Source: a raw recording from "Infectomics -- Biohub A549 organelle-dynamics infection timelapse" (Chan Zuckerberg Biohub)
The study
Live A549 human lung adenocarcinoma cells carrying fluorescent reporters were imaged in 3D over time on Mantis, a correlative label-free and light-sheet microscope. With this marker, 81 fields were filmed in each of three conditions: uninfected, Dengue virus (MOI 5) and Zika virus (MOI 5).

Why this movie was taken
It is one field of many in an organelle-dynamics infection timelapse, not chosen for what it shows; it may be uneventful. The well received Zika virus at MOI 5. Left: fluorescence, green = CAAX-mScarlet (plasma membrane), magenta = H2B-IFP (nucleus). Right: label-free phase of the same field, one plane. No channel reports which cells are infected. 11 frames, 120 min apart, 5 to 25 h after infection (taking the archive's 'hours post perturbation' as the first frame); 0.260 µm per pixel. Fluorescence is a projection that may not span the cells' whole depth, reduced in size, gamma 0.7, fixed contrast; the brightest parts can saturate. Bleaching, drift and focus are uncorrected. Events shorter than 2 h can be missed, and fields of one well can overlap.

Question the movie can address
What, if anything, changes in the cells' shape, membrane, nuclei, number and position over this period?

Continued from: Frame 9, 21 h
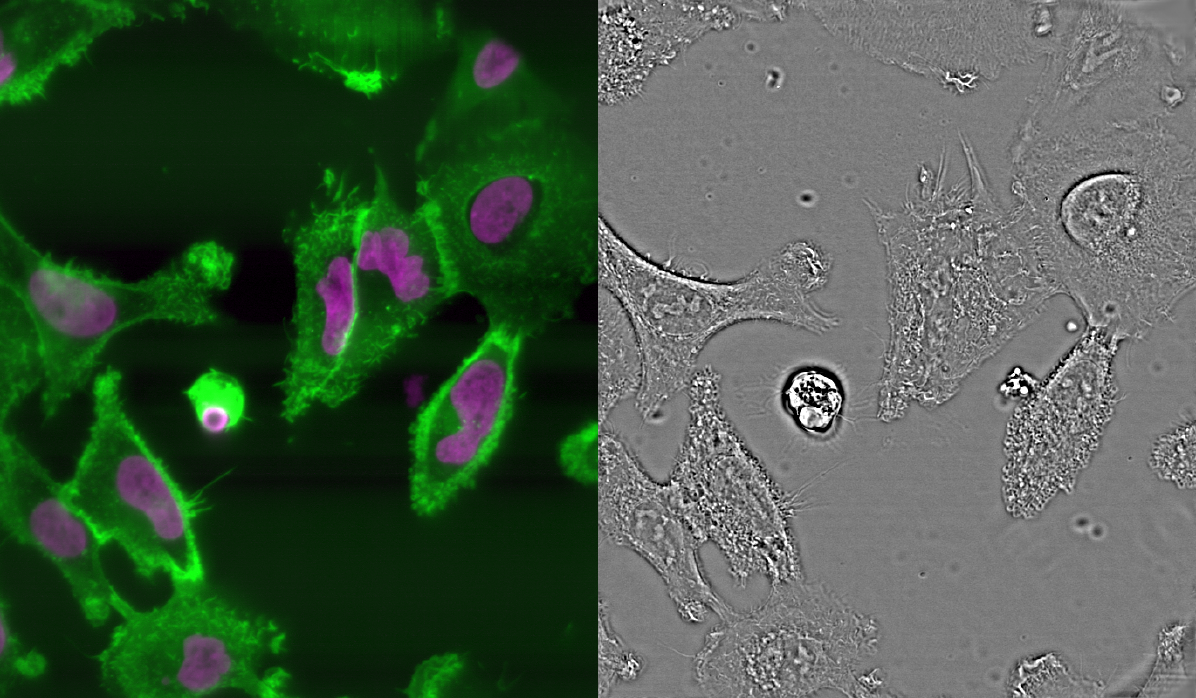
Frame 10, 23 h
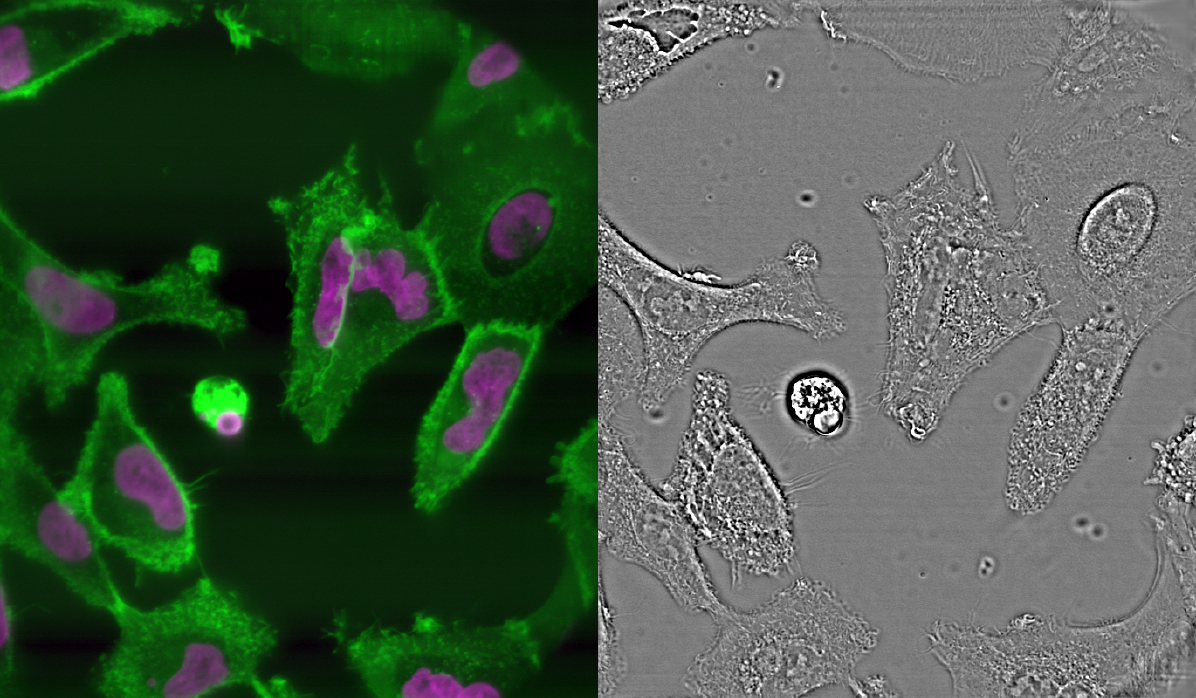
The surviving cells keep remodelling around lasting contacts, while indented nuclei become more widespread. The probable daughters stay joined and now share one tapered lower tip. Their CAAX-rich border partly overlies both nuclei, so one cell probably slides over the other. The right nucleus has opened into a lobed arch around the CAAX-poor zone, which is granule-packed in phase, so its deformation is lasting rather than brief post-mitotic shaping.

The lower-right cell has replaced its narrow neck with a broad front against the upper-right cell, and its nucleus stays constricted. The corpse's former partner has pulled back from the bottom cell, and its nucleus has become kidney-shaped. A cell with a lobed nucleus has entered from below.

In the upper-right cell, the CAAX-poor oval has widened to about 340 µm², from about 240 at 15 h, while H2B again fills only part of it and has lost about a third of its signal. Part of the nucleus leaving the imaged depth would explain the H2B loss; dilated perinuclear ER could contribute to the widening. The upper-left cell shows large, sharply rimmed clear areas in phase that were absent from its visible part at 21 h. Zika is known to vacuolate ER in other cell types [PMC6971992], but no marker tests that here. The corpse remains unengulfed, and no second death is visible.

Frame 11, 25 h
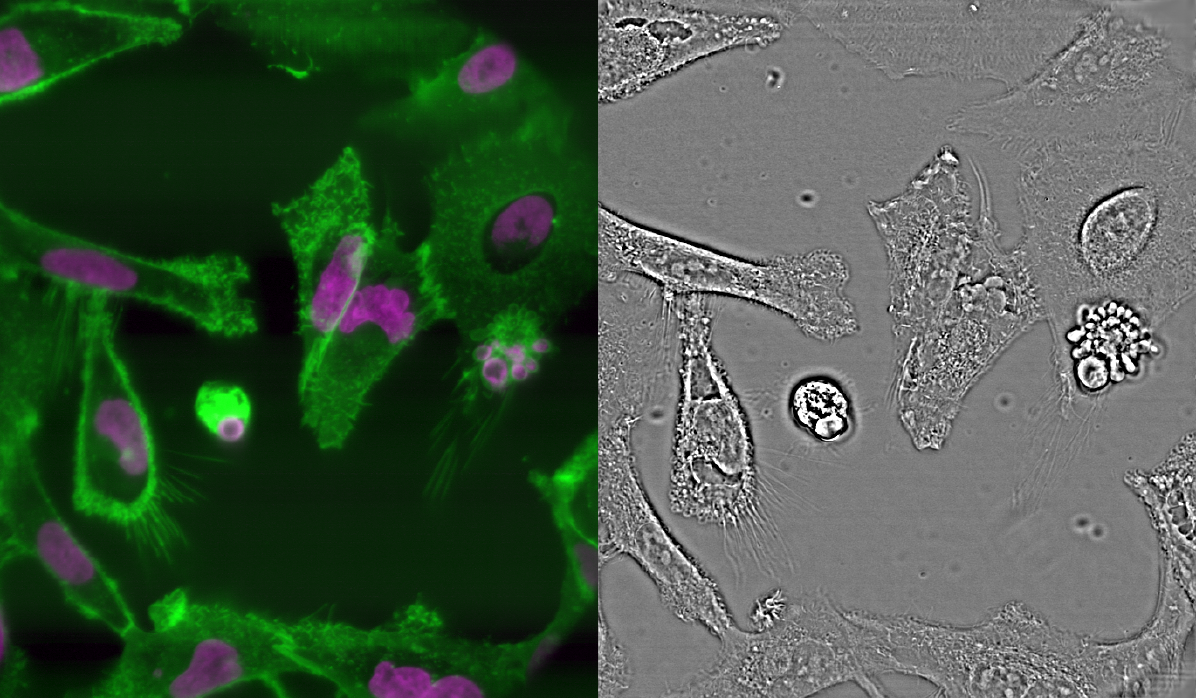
The lower-right cell has died within this interval, by the same apoptosis-like route as the first. Its spread body has collapsed into a cluster of blebs at the end that touched the upper-right cell, and its H2B has broken into separate rounded bodies, some ring-like. CAAX-rich fibres still mark where its far end was anchored, so contraction outpaced release of adhesions. This cell had carried a bent, constricted nucleus for about 8 h, unlike the first to die, but other indented cells survive, so nuclear shape remains a poor predictor. Similar blebbed corpses appear in other Zika fields of this well but not in three uninfected fields filmed to 25 h, which favours a viral contribution. With one well of each compared and no infection marker, this does not show that either dead cell was infected.

The first corpse's former partner has narrowed, shed retraction fibres and regained contact with the left-edge cell. Phase now shows sharply rimmed clear areas beside its nucleus, possibly vacuoles or dilated ER, and a cell at the right edge has them too. Rounded structures at the right probable daughter mostly coincide with its H2B, so they are largely nuclear lobes. Both cells stay attached with uncondensed chromatin, and the first corpse remains unengulfed.

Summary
A549 cells crawl by extending ruffled fronts, gripping the substrate and retracting their rears, while adhesions to neighbours form and break. From 5 to 9 h the central cells separated through thinning tethers. By 11 h two had met along a CAAX-rich border, and by 15 h migration had linked most groups into a loose network. Lobed or indented nuclei then became more evident, often beside CAAX-poor, granule-packed zones where organelles or cytoskeleton may press on them.

Between 15 and 17 h the upper central cell died in an apoptosis-like way, with membrane blebbing and compacted, fragmented H2B; its corpse was still present at 25 h. The flat upper cell very probably divided between 17 and 19 h, leaving two nuclei with nearly equal H2B, although no mitotic figure was caught. Between 23 and 25 h the lower-right cell died similarly, while sharply rimmed clear areas were conspicuous in several survivors. Most cells stayed attached and motile, so the visible damage was scattered rather than general. Zika could have caused it, but no marker shows which cells were infected.

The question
The movie answers the descriptive question in part. Position and shape clearly change throughout, as cells separate (5 to 9 h), rejoin (11 h) and form a network (15 h). CAAX-mScarlet shows ruffles, borders and retraction fibres being remodelled, then blebbing in the two deaths (17 and 25 h). Some nuclei become lobed (15 to 25 h), though notched nuclei were already present at 5 h, and one indentation reversed. H2B dimming probably reflects bleaching; in the upper-right cell a sudden loss at 17 h recovered by 19 h, so part of that nucleus probably left the imaged depth. Net cell number is unresolved: two deaths and one probable division are offset by cells crossing the field edge. Attribution to Zika is supported only by comparison. Two other Zika fields also show blebbed corpses and rimmed clear areas late on, and three uninfected fields show no blebbed corpse and fill with cells. Those are single wells that also differ in crowding, and infection of individual cells is not reported.

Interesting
1. Some lobed nuclei curve around CAAX-poor zones (15 to 25 h). Zika replication vesicles gather on one side of the nucleus in infected A549 cells [PMC13288479], so virus-remodelled ER or cytoskeleton could be pressing on them; faulty mitosis could also contribute. Uninfected fields contain such nuclei too. By a crude outline measure, about four in five nuclei were indented at 25 h in two other Zika fields against about one in three in three uninfected fields, from about two in five in both at 5 h. The late rise is suggestive, the cause uncertain. ER, tubulin and viral double-stranded RNA labels, with blinded scoring across more wells, would test it.

2. Sharply rimmed clear areas lie in several attached cells by 25 h, in some beside the nucleus. They could be dilated ER, as Zika produces in other cell types [PMC6971992], endosomal vacuoles or macropinosomes. I am fairly confident they are real compartments, but not of their identity. ER and LAMP1 markers, a fluid-phase dextran pulse and viral envelope staining would separate these.

3. Both dying cells packed H2B into ring-like bodies, and the first corpse remained for at least 8 h without visible engulfment. This fits apoptosis with inefficient clearance by sparse neighbours. Apoptosis is likely, poor clearance less certain. Zika need not kill A549 cells quickly: after a low dose, normal A549 cultures survived for six days while cells lacking RIG-I died [PMC7349056]. A caspase-3 reporter, a caspase inhibitor and a pH-sensitive corpse label, filmed every few minutes beside uninfected wells, would test cause and clearance.

